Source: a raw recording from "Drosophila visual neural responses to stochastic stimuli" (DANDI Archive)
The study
The authors image neurons of the motion-detection circuit in the optic lobe of living fruit flies viewing visual stimuli. They alter ion channel expression in single cell types to ask how the timing of excitatory and inhibitory inputs bears on the speed tuning of motion detection.

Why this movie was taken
It is a control recording (female, Mi1_GC6f, no manipulation listed) of Mi1 neurons, excitatory medulla inputs to the direction-selective T4 cells; other files have channel manipulations in Mi1. One panel shows two-photon fluorescence (930 nm excitation) of GCaMP6f, brighter when calcium rises. The clip runs 0 to 59.69 s in 195 frames, each the average of 4 raw frames (about 0.31 s), so faster changes are blurred. Times assume 13 Hz imaging; the series header says 3 Hz, taken to be an error. Stored frames appear already motion-corrected, which can leave jumps and black margins; bleaching is not corrected. Smoothing is 1 px, contrast fixed, gamma 0.9. Scale, orientation and the stimulus during this clip are not recorded. Horizontal stripes or uniform flicker are probably stray stimulus light.

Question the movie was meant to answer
How does calcium in unmanipulated Mi1 neurons vary over time, and where, during a visual stimulus session?

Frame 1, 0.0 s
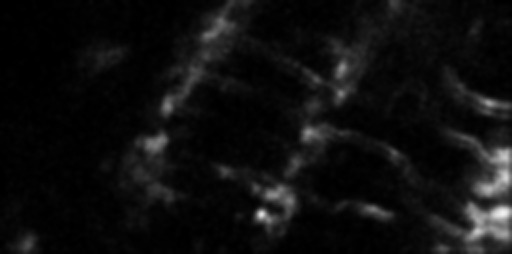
Mi1 neurons are columnar cells of the fly medulla, repeated roughly once per point in visual space. Known work places their cell bodies in the outer cortex; each sends a neurite inward that arborizes mainly in layers M1, M5 and M9-10. L1 releases glutamate onto Mi1, and less of it when light increases, so Mi1 is relieved of inhibition and depolarizes; glutamate acts through the chloride channel GluClα, but GABA also contributes to the ON response [PMC6845231]. Mi1 then releases acetylcholine onto T4 dendrites in M10, supplying fast excitation that T4 combines with offset and inhibitory inputs to compute direction. This control asks when and where calcium rises in unmanipulated Mi1, the baseline for the channel manipulations.

Here the Mi1 processes form two bands of terminals linked by thin, roughly parallel neurites, with further neurites running to a brighter cluster at the tissue edge. That fits the layered plan: the two bands are probably M9-10 and M5, and the cluster M1 arbors, though orientation is unrecorded and cell bodies are not excluded.

GCaMP6f is brightest in that edge cluster and in patches along the bands, and dim in most connecting neurites. Arbors hold more membrane and indicator per volume, and expression varies between cells, so one frame cannot separate high calcium from abundant sensor. Activity will have to show as change over time.

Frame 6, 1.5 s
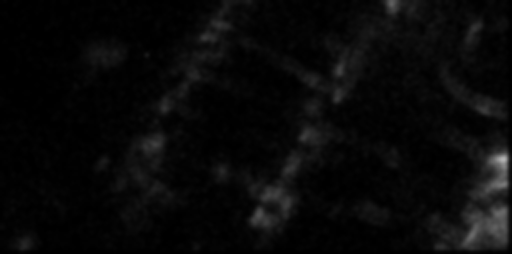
Mi1 calcium probably falls in these first frames, in some columns before others. At one end of both bands (the upper columns) and in their middle, GCaMP6f declines steadily from the start and has lost 40-50% by 1.2 s, while outlines stay crisp. The arbors at the other end (the lower columns), with the neurite running from them toward the edge cluster, keep their signal until about 0.9 s and then dim too. By 1.5 s both bands and most neurites are weak.

A gradual fall that keeps pace in both layers of the same columns fits calcium clearance filtered by the sensor's own decay. Renewed L1 glutamate as light dims could hyperpolarize Mi1 in this way, but no stimulus record confirms it.

Brain movement adds to the loss. At 1.5 s outlines soften and the thinnest neurites almost vanish, and a spot at the far end of the middle band becomes clearer from 0.9 s, as if other tissue were entering focus. From 0.6 s a sideways shift also cuts into the edge cluster, so the cluster's drop is less certain than that of the bands.

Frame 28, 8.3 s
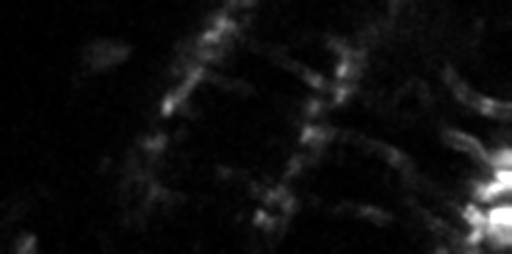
Mi1 neurons probably raise calcium twice here, from about 3.1 s and again by 8.3 s. Between 2.8 and 3.1 s GCaMP6f climbs in the lower and middle arbors of both bands, several neurites and the edge cluster, whose middle element gains about fourfold; the upper arbors peak later, near 3.7 s. All bands have dimmed by 4.9 s and further by 6.2 s. The patch beyond the far band does not dim with them but slowly brightens from about 4.6 s, arguing against a change in laser power.

Columns differ: by 8.3 s the upper arbors of both bands brighten strongly, while the lower ones change less, as expected if columns see different light. Light increments relieving L1 inhibition could drive this, but the stimulus is unknown.

The middle and lower elements of the edge cluster brighten from about 6.5 s, more than a second before the bands, which jump only between 7.7 and 8.3 s. The cluster's uppermost element waits and joins the bands at that moment. The early elements therefore probably belong to columns whose deeper arbors lie outside this plane, although calcium confined to one compartment is not excluded; softened, doubled neurites at 8.3 s show that movement also contributes.

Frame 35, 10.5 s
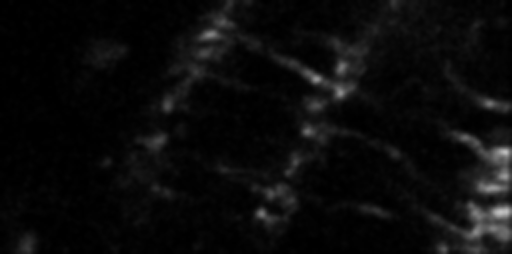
Mi1 calcium probably stays raised, unevenly, from 8.3 to about 9.8 s and then falls in all visible columns. The upper arbors of both bands are brightest near 8.9 s and remain high until 9.8 s. The lower arbors sag at 9.2 s, then GCaMP6f there roughly doubles by 9.8 s, above its 8.3 s level, along with the neurite running from them toward the edge cluster. Columns therefore still differ in timing, as they would if each saw its own patch of light. From 9.8 to 10.5 s the bands, neurites and edge cluster lose a similar share of their signal, mostly 40-60%, as calcium clearance across many cells would produce.

Brain movement still limits this reading. Several neurites appear doubled with a similar offset until 10.2 s, probably because displaced raw frames were averaged. At 10.5 s they are single and crisp, so blur alone does not explain the dimming, and one neurite linking the bands stays clear while nearby arbors fade. The patch beyond the far band also weakens from a small peak of its own near 8 s, without following the dips and rises of the arbors closely.

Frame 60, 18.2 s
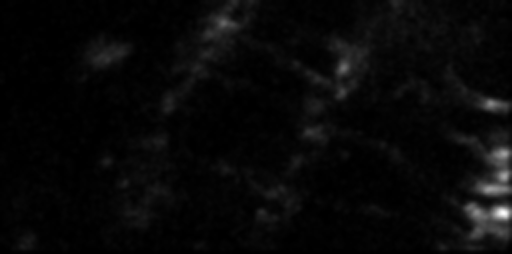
Mi1 columns again take turns rather than brightening together. The middle columns brighten by 12.0 s and again at 13.8 s, when GCaMP6f about doubles within 0.3 s in the middle arbors of both bands, their neurite toward the edge cluster and the cluster's lower element. The lower near-band arbors share both rises more weakly, while the upper arbors keep declining from 10.5 s. Outlines stay fairly sharp through these changes, so calcium is the likelier cause.

From 15.7 to 16.9 s both bands and their linking neurites fade almost to background. The neurites become faint but no wider, so falling calcium explains this better than loss of focus. Meanwhile the cluster's middle element peaks near 16.0 s and the patch beyond the far band brightens smoothly without changing outline, which rules out a loss of laser power. The patch is probably a separate active cell or process with its own timing, though tilt is not fully excluded.

By 17.5 s the upper arbors of both bands recover, with the neurite between them and the cluster's uppermost element, and the rest are still dim at 18.2 s. Matched recovery in all three places fits depolarization spreading through individual Mi1 cells. Within the edge cluster, neighbouring elements peak at different times, probably as separate columns.

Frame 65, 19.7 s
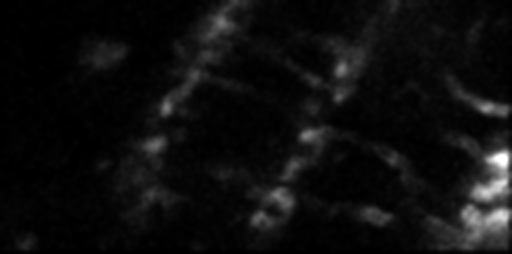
The Mi1 columns left dim at 18.2 s now recover, probably through a real calcium rise. Until 19.1 s their arbors stay faint, while those at the already recovered end remain brighter. By 19.4 s GCaMP6f brightens in the lower near-band arbors, in parts of the far band and in neurites running toward the edge cluster, and the bands rise further by 19.7 s. Signal appearing in arbors and neurites within about 0.6 s fits depolarization spreading through whole Mi1 cells, perhaps as light relieves L1 inhibition.

The edge cluster has nearly the same outlines at 18.2 and 19.4 s, so the focal plane there was probably similar and focus alone is a poor explanation. Movement does intrude: neurites double at 18.8–19.1 s, and at 19.7 s the cluster broadens and merges as it brightens, so its final rise is less certain. The patch beyond the far band dims as the bands brighten, the reverse of 15.7–16.9 s; tilt or a differently tuned cell could cause this.

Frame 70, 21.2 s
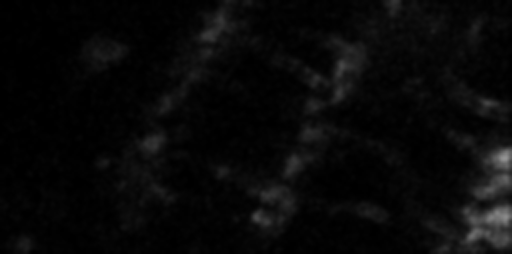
Mi1 calcium probably peaks near 20.0–20.3 s and then falls across nearly all visible columns, rather than in turns as before. GCaMP6f brightens in both bands and their neurites, then drops by 20.6 s, sooner in the far band than in the near band. By 21.2 s both bands are dim and most neurites are barely visible. A fade over about 0.9 s is compatible with calcium clearance plus the sensor's own decay. If light dimmed across the field, renewed L1 glutamate could hyperpolarize many Mi1 cells together, but the stimulus is unknown.

Timing still differs within the edge cluster: one element is brightest at 19.7 s and weaker by 20.6 s, while its lower neighbour stays strong until 20.6 s, as separate columns might.

Doubled neurites at 20.0–20.3 s show movement during the peak. Outlines are clear at 20.6 s despite the dimming, favouring falling calcium, but later softening, and slight dimming of the patch beyond the far band, leave room for a depth shift.

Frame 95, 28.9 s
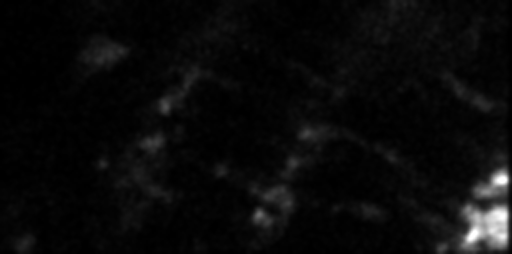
Mi1 calcium probably rises in the bands near 22-23 s, falls to a low, and then rises sharply in the edge cluster. GCaMP6f brightens in the lower arbors of both bands and their neurite by 22.2 s, then in the middle and upper arbors at 23.1 s, where the middle far-band arbors reach about three times their 21.8 s level. By 25.5 s the bands have sunk almost to background, where they stay through 27.1 s.

The cluster looks weakest at 23.7 s, but a sideways shift then pushes its outer elements out of view. From 24.0 to 27.1 s its middle and lower elements hold moderate, uneven signal while the bands are dim. Between 27.1 and 27.7 s the cluster brightens strongly, its lower elements two- to threefold, with smaller rises in the upper and lower arbors of both bands and in the patch beyond the far band. The uppermost element fades again with the upper arbors by 28.3 s, while its lower neighbours are still bright at 28.9 s, despite another shift at 28.0-28.3 s.

That shared fading suggests that the uppermost element and the upper arbors belong to the same cells. The lower elements may belong to columns whose deeper arbors lie out of plane, although calcium could also be compartmentalized. Their signal outlasts GCaMP6f decay, suggesting sustained or repeated input.

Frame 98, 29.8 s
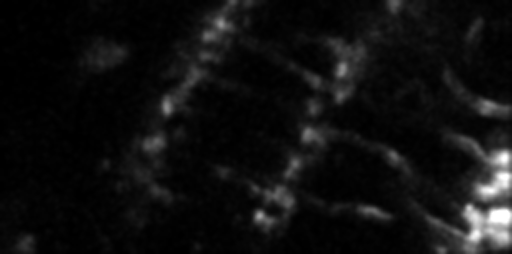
Mi1 calcium probably rises across nearly all visible columns, most strongly in the upper ones. GCaMP6f is low in both bands at 29.2 s, then climbs in two steps to 29.8 s: about five- to sixfold in the upper arbors of both bands, and less, up to about threefold, in the middle and lower arbors. The edge cluster's uppermost element, and the neurite leading to it, brighten over the same two steps. A joint rise in both layers, a neurite and the cluster fits depolarization spreading through whole Mi1 cells, perhaps as light relieves L1 inhibition.

Brain movement sharpens the step. A sideways shift that had hidden the outer edge of the cluster ends by 29.5 s, and neurites look crisper. But the part of the uppermost element lying away from that edge rises about sevenfold, and the neurites were no wider at 29.2 s, so refocusing alone explains this poorly. The process near the cluster broadens again at 29.8 s, so movement persists. The patch beyond the far band stays nearly steady, as an independent structure might.

The uppermost element rising with the upper arbors supports their belonging to the same columns and gives no sign of calcium confined to one compartment.

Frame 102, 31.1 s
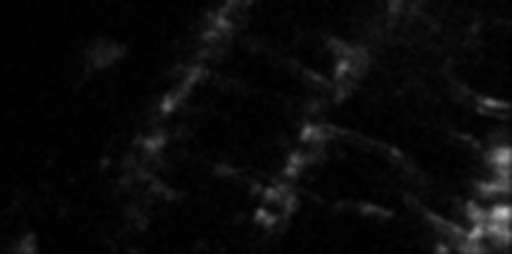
Mi1 calcium probably falls from its peak near 29.8 s, first and most steeply in the edge cluster. GCaMP6f there drops sharply by 30.2 s and declines more slowly to 31.1 s, while both bands fade only gradually until 30.8 s. The bands' upper arbors and the neurites between them then dim quickly, whereas the lower near-band arbors and a neurite running from that band to the cluster hold up better. A fast-then-slow fall resembles calcium clearance filtered by the sensor's decay, and the uneven timing again suggests separately driven columns. Restored L1 glutamate could cause the fall, but the stimulus is unknown.

Doubled neurites at 30.2, 30.5 and 31.1 s show movement, which spreads signal and exaggerates dimming. At 30.8 s, however, most neurites are crisp and the cluster is still far below its peak, so blur alone is insufficient. The patch beyond the far band changes little. The process beside the cluster nearly vanishes by 31.1 s, where a depth shift could contribute.

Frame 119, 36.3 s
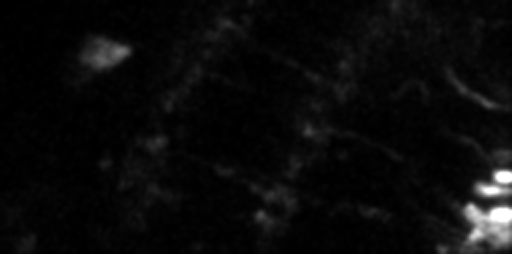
Mi1 calcium rises twice more in the bands, and then the edge cluster climbs while both bands stay weak. At 31.4-31.7 s GCaMP6f recovers in upper, middle and lower arbors, close to its 29.8 s level, and fades by 32.9 s. At 33.5 s only part of the tissue responds: the middle arbors of both bands, their neurite toward the cluster and the cluster's lower element brighten, while the upper arbors stay dim. By 34.5 s all are low.

The cluster then climbs steeply by 35.4 s and further by 36.3 s, about sixfold in its middle element and at least twofold in its lower one, where the display nears its ceiling. Its lowest elements keep similar outlines, so calcium is the likelier cause. The uppermost element stays dim, like the upper arbors.

The patch beyond the far band brightens about fivefold over the same interval without changing position or outline. That points to a calcium rise in the patch itself, probably a cell body or process outside the Mi1 layers, rather than tissue entering focus. Several neurites are crisp at 36.3 s while the arbors remain dim, so the bands' weakness is probably real. The active cluster elements may belong to columns whose deeper arbors lie outside this plane; calcium differing between compartments remains possible.

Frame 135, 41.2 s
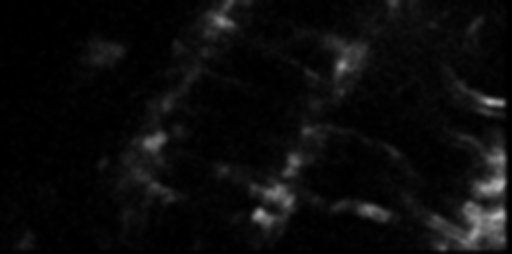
Mi1 elements in the edge cluster probably hold raised calcium for several seconds, and the bands regain signal before the cluster drops. GCaMP6f in the middle and lower elements stays near the display ceiling from 36.3 to about 39.7 s, eases by 40.3 s and drops at 40.6-40.9 s. The plateau outlasts GCaMP6f decay, suggesting sustained or repeated drive.

The upper arbors of both bands make small paired rises near 37.2 and 38.2 s, together with the cluster's uppermost element, again as one set of columns would. By 39.7 s upper and lower arbors brighten about twofold while the middle arbors change less. The lower arbors and the neurite running from the near band toward the cluster are strongest at 41.2 s.

The patch beyond the far band peaks at 36.6-37.8 s and then decays smoothly, losing about two thirds of its signal by 39.4 s, before the bands recover. This slow decay in an unchanged outline looks like calcium clearing from a separate structure, not a mirror image caused by tilt. Doubled neurites and a blank margin from 40.6 s show displacement that hides the cluster's outer edge. Several parts of the cluster lying further inward fall much less, so the final drop is exaggerated.

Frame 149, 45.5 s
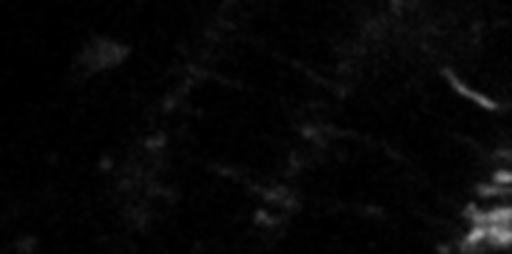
The upper columns and, more weakly, the lower ones rise briefly at 42.2 s, then the middle columns undergo a larger calcium rise near 43.4 s before both bands fall. The upper arbors, lower near-band arbors and the cluster's uppermost element gain modestly at 42.2 s and ease by 42.8 s. Within the next 0.6 s GCaMP6f about doubles in the middle far-band arbors, in the neurite running from the near band toward the cluster and in the cluster's lower element, while the upper arbors change little. Arbors and neurite rising together fits depolarization spreading through whole cells, perhaps as light relieves L1 inhibition.

By 44.0 s the upper arbors have dimmed while the mid-band arbors and lower cluster stay bright. Both bands then fade almost to background by 45.5 s, and the cluster's lower element falls to less than half its peak. Several neurites stay thin and sharp though faint, so falling calcium is the likelier cause. Similar lows occurred near 6, 17, 27 and 35 s, so the drive to many columns seems to wane repeatedly, roughly every ten seconds.

The patch beyond the far band starts to brighten and a stretch of the curved process near the cluster becomes crisp. A depth shift could contribute to that process, but is not needed for the bands.

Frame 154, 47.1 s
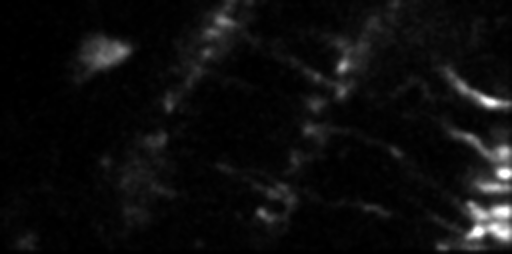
Mi1 calcium probably rises again in the upper columns and the edge cluster. GCaMP6f stays low until 46.2 s, then climbs from 46.5 s, and by 47.1 s the upper arbors of both bands are five- to sixfold brighter, with the neurite linking them and the cluster's uppermost element. The middle and lower arbors only about double from a very low level. Recovery in both layers of the same columns again fits depolarization spreading through whole cells, perhaps under light that reached only some columns.

The lower cluster is crisp at both 45.5 and 47.1 s with similar outlines, yet much brighter at the end, which favours calcium. Doubled neurites at 46.8 s become single by 47.1 s, so steadier tissue exaggerates the last step. A neurite and its terminal element emerge beside the cluster; because they brighten with the upper arbors, rising calcium probably reveals them, with focus as a lesser possibility.

The patch beyond the far band brightens about fourfold in the same second, keeping its outline, so it too is probably active. It now rises with the upper columns, so its earlier opposite changes were not a fixed relationship.

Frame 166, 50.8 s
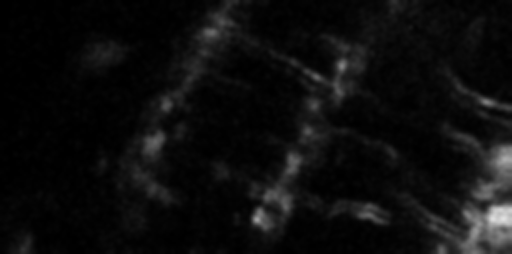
Mi1 calcium probably rises in the upper columns first and in the lower columns about two seconds later. After a brief dimming at 47.7-48.0 s, when doubled neurites show movement, GCaMP6f recovers by 48.3 s and peaks near 48.6 s in the upper arbors of both bands, with the neurite linking them close behind, then eases with a smaller rise at 49.8 s. By 50.8 s the lower arbors of both bands brighten, as does the neurite running from the near band toward the edge cluster. That neurite is visibly doubled, which should spread and weaken its signal, so a real calcium rise is likely. Signal in both layers and a neurite again fits depolarization of whole cells, perhaps as light reaches different columns in turn.

Within the edge cluster, the uppermost element exceeds its 47.1 s level at 48.9 and 49.8 s, alongside the upper arbors, while the middle element stays below. The elements thus behave as separate columns.

The patch beyond the far band decays smoothly from its peak at 47.1 s to about a quarter of it by 50.2 s, as calcium clearing slowly from a separate structure would. The curved process weakens too; a slow depth drift could contribute there, but matched gains in both bands make it a poor explanation for the lower columns.

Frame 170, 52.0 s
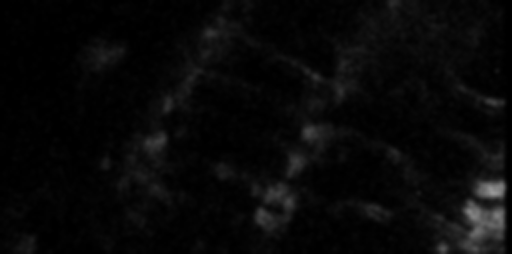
Mi1 calcium probably falls in the upper columns from 50.8 s, and in the lower columns only after 51.7 s. At 51.1 s the doubled neurites become single and crisp, and GCaMP6f is strong in the lower arbors and the neurite running from them toward the edge cluster. These lower arbors hold nearly the same level until 51.7 s, while the upper arbors lose over 40% by 51.4 s; both are dim by 52.0 s. Blur contributes at 51.4-51.7 s, but the neurite linking the upper arbors is again fairly distinct at 52.0 s and still faint, so calcium clearance is likely too.

The edge cluster splits in the same way. Its uppermost element fades along with the upper arbors through 51.7 s, while lower elements brighten at that moment, including parts lying well inside the view. Separately driven columns explain this. At 52.0 s, however, a sideways shift exposes a blank margin and hides the outer elements, so the uppermost element's near disappearance and part of the sudden drop are displacement. The curved process and the patch beyond the far band dim only modestly.

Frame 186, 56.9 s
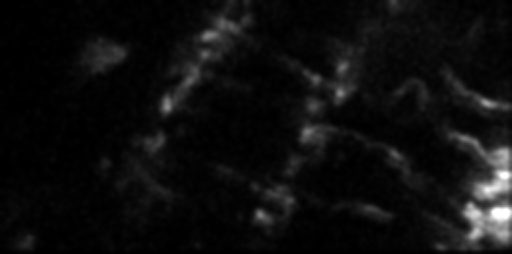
Mi1 columns probably raise calcium in two different groups here, the lower columns first and the upper columns about three seconds later. GCaMP6f climbs in both bands by 53.2 s. By 54.5 s it is strong in the lower arbors of both layers and the neurite running from the near band toward the edge cluster, while the upper arbors have faded. Both bands then sink to a low at 56.0 s, another in the series spaced by roughly ten seconds. By 56.9 s the upper arbors, their linking neurite, the mid-band neurite and the cluster brighten, but the lower arbors recover only partly.

Neurites are similarly crisp at 53.5, 55.4 and 56.9 s, so blur cannot explain the switch; blur adds to the 56.0 s low, but the bands were already as dim at 55.7 s. Light reaching different columns in turn could drive it. The patch beyond the far band brightens from 55.4 s, probably through activity of its own as before, and the curved process becomes visible by 56.9 s with the upper columns.

The cluster's upper element and its neurite return by 53.5 s as the margin closes, so the split at 52.0 s was partly displacement.

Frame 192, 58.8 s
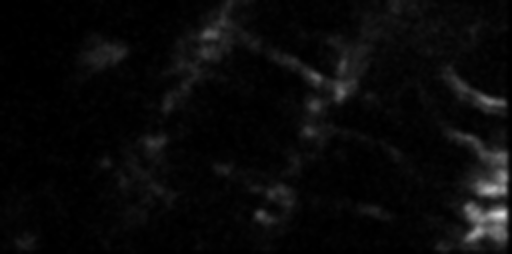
Mi1 calcium probably stays raised in the upper columns until about 57.8 s, then falls there. GCaMP6f strengthens in the upper arbors of both bands and in the neurite linking them, even while that neurite is doubled at 57.5 s, so a real rise is likely. The lower arbors and the mid-band neurite weaken, again suggesting separately driven columns. From 57.8 to 58.8 s the upper arbors lose about half their signal. Renewed L1 inhibition could cause this, though the stimulus is unknown.

The cluster is still strong and sharply outlined at 58.2 s, then its outer elements drop within about 0.3 s as a sideways shift exposes a margin. Parts of the lower elements lying further inward change little at that moment, so most of the step is displacement. The inward part of the uppermost element falls by 58.8 s together with the upper arbors, which is more probably calcium.

The linking neurite remains clear at 58.8 s while the arbors fade, so focus has not been lost there; it is dimming too, only more slowly. The patch beyond the far band fades gradually from a peak near 57 s, and the curved process weakens.

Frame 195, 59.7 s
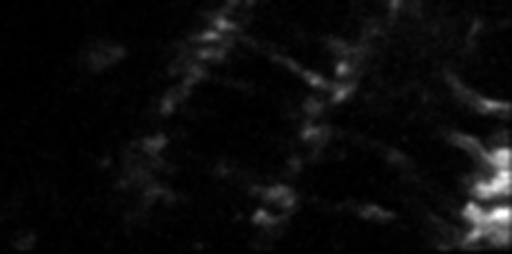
Mi1 calcium probably rises again in the upper columns and the edge cluster as the clip ends. GCaMP6f stays low in the upper arbors through 59.4 s. By 59.7 s it gains about half again in the upper arbors of both bands, while the cluster's uppermost element brightens severalfold. Neurites near the cluster are doubled at that moment, which should spread signal, so a real calcium rise is likely. Relief from L1 inhibition could drive it, though the stimulus is unknown.

The cluster's middle and lower elements already look brighter at 59.4 s, but the blank margin closes and the neurites become single and sharp between 59.1 and 59.4 s, so much of that earlier step is probably steadier, better-exposed tissue. One of the lower elements, measured away from the edge, gains mainly at 59.7 s, with the upper columns.

The lower arbors gain little, consistent with separately driven columns. The patch beyond the far band keeps fading, so it does not simply follow the upper columns. The clip ends before this rise can be followed to its peak or decay.

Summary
Mi1 neurons carry light-increment signals through the medulla. In known work, brighter light reduces glutamate release from L1, Mi1 depolarizes with a further contribution from GABA [PMC6845231], and its acetylcholine excites T4 dendrites. Here two bands of arbors (probably M9-10 and M5), their linking neurites and a bright edge cluster (probably M1) show repeated GCaMP6f changes, most of them probably calcium.

Both bands sink almost to background about every 10 s (near 6, 17, 27, 35, 46 and 56 s) and brighten between. Across most columns signal peaks near 20, 30 and 31.5 s. At other times groups of columns take turns: upper at 8.9, 48.6 and 57.5 s, middle at 13.8, 33.5 and 43.4 s, lower at 50.8 and 54.5 s. Parts of the cluster brighten while the bands stay weak, from 6.5, 27.1 and 35 s. Brain movement recurs, doubling neurites and pushing the cluster's outer elements out of view (for example 23.7, 28.3, 40.9, 52.0 and 58.5 s), but neurites are no wider in dim than in bright phases, so loss of focus does not explain most band changes.

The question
The movie answers this in good part. Calcium in unmanipulated Mi1 probably fluctuates over about one to several seconds on top of a roughly 10 s cycle. It changes column by column: within the upper, middle or lower group, arbors of both bands and their neurites rise and fall together, while groups differ. At 50.8 s the lower arbors and the neurite from near band to cluster are prominent, whereas at 59.7 s that neurite is weaker and the cluster and upper arbors are bright. The proportional swing is largest in the upper arbors and parts of the cluster, roughly eight- to tenfold. Without stimulus timing, a stable focal plane or single-cell tracing, I cannot assign any rise to light or measure response kinetics.

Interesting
1. The roughly 10 s cycle appears in both bands and in the patch beyond the far band, and two of three other control flies fluctuate with the same period. A repeating stimulus is the likeliest cause, though a slow internal rhythm or stimulus-locked movement is possible. I am confident in the cycle within this one-minute clip, moderately in its cause. Aligning the trace to the stimulus, and repeating it in darkness, would decide.

2. The cluster's uppermost element follows the upper arbors closely throughout, but its lower elements do not follow the visible arbors and can stay bright for seconds (35-40 s). They probably belong to columns whose deeper arbors lie outside this plane; calcium regulated separately in Mi1 compartments is the alternative. Confidence is moderate. Sparse labelling with volumetric imaging and a calcium-independent red marker would separate these.

3. The patch beyond the far band brightens four- to fivefold near 37 and 47 s and more weakly near 8, 19, 28 and 57 s, then decays over seconds, always with the same outline. It is probably an active cell body or process outside the Mi1 layers rather than a sign of tissue tilt. Confidence is moderate. Tracing its identity and imaging several depths with a red marker would decide.

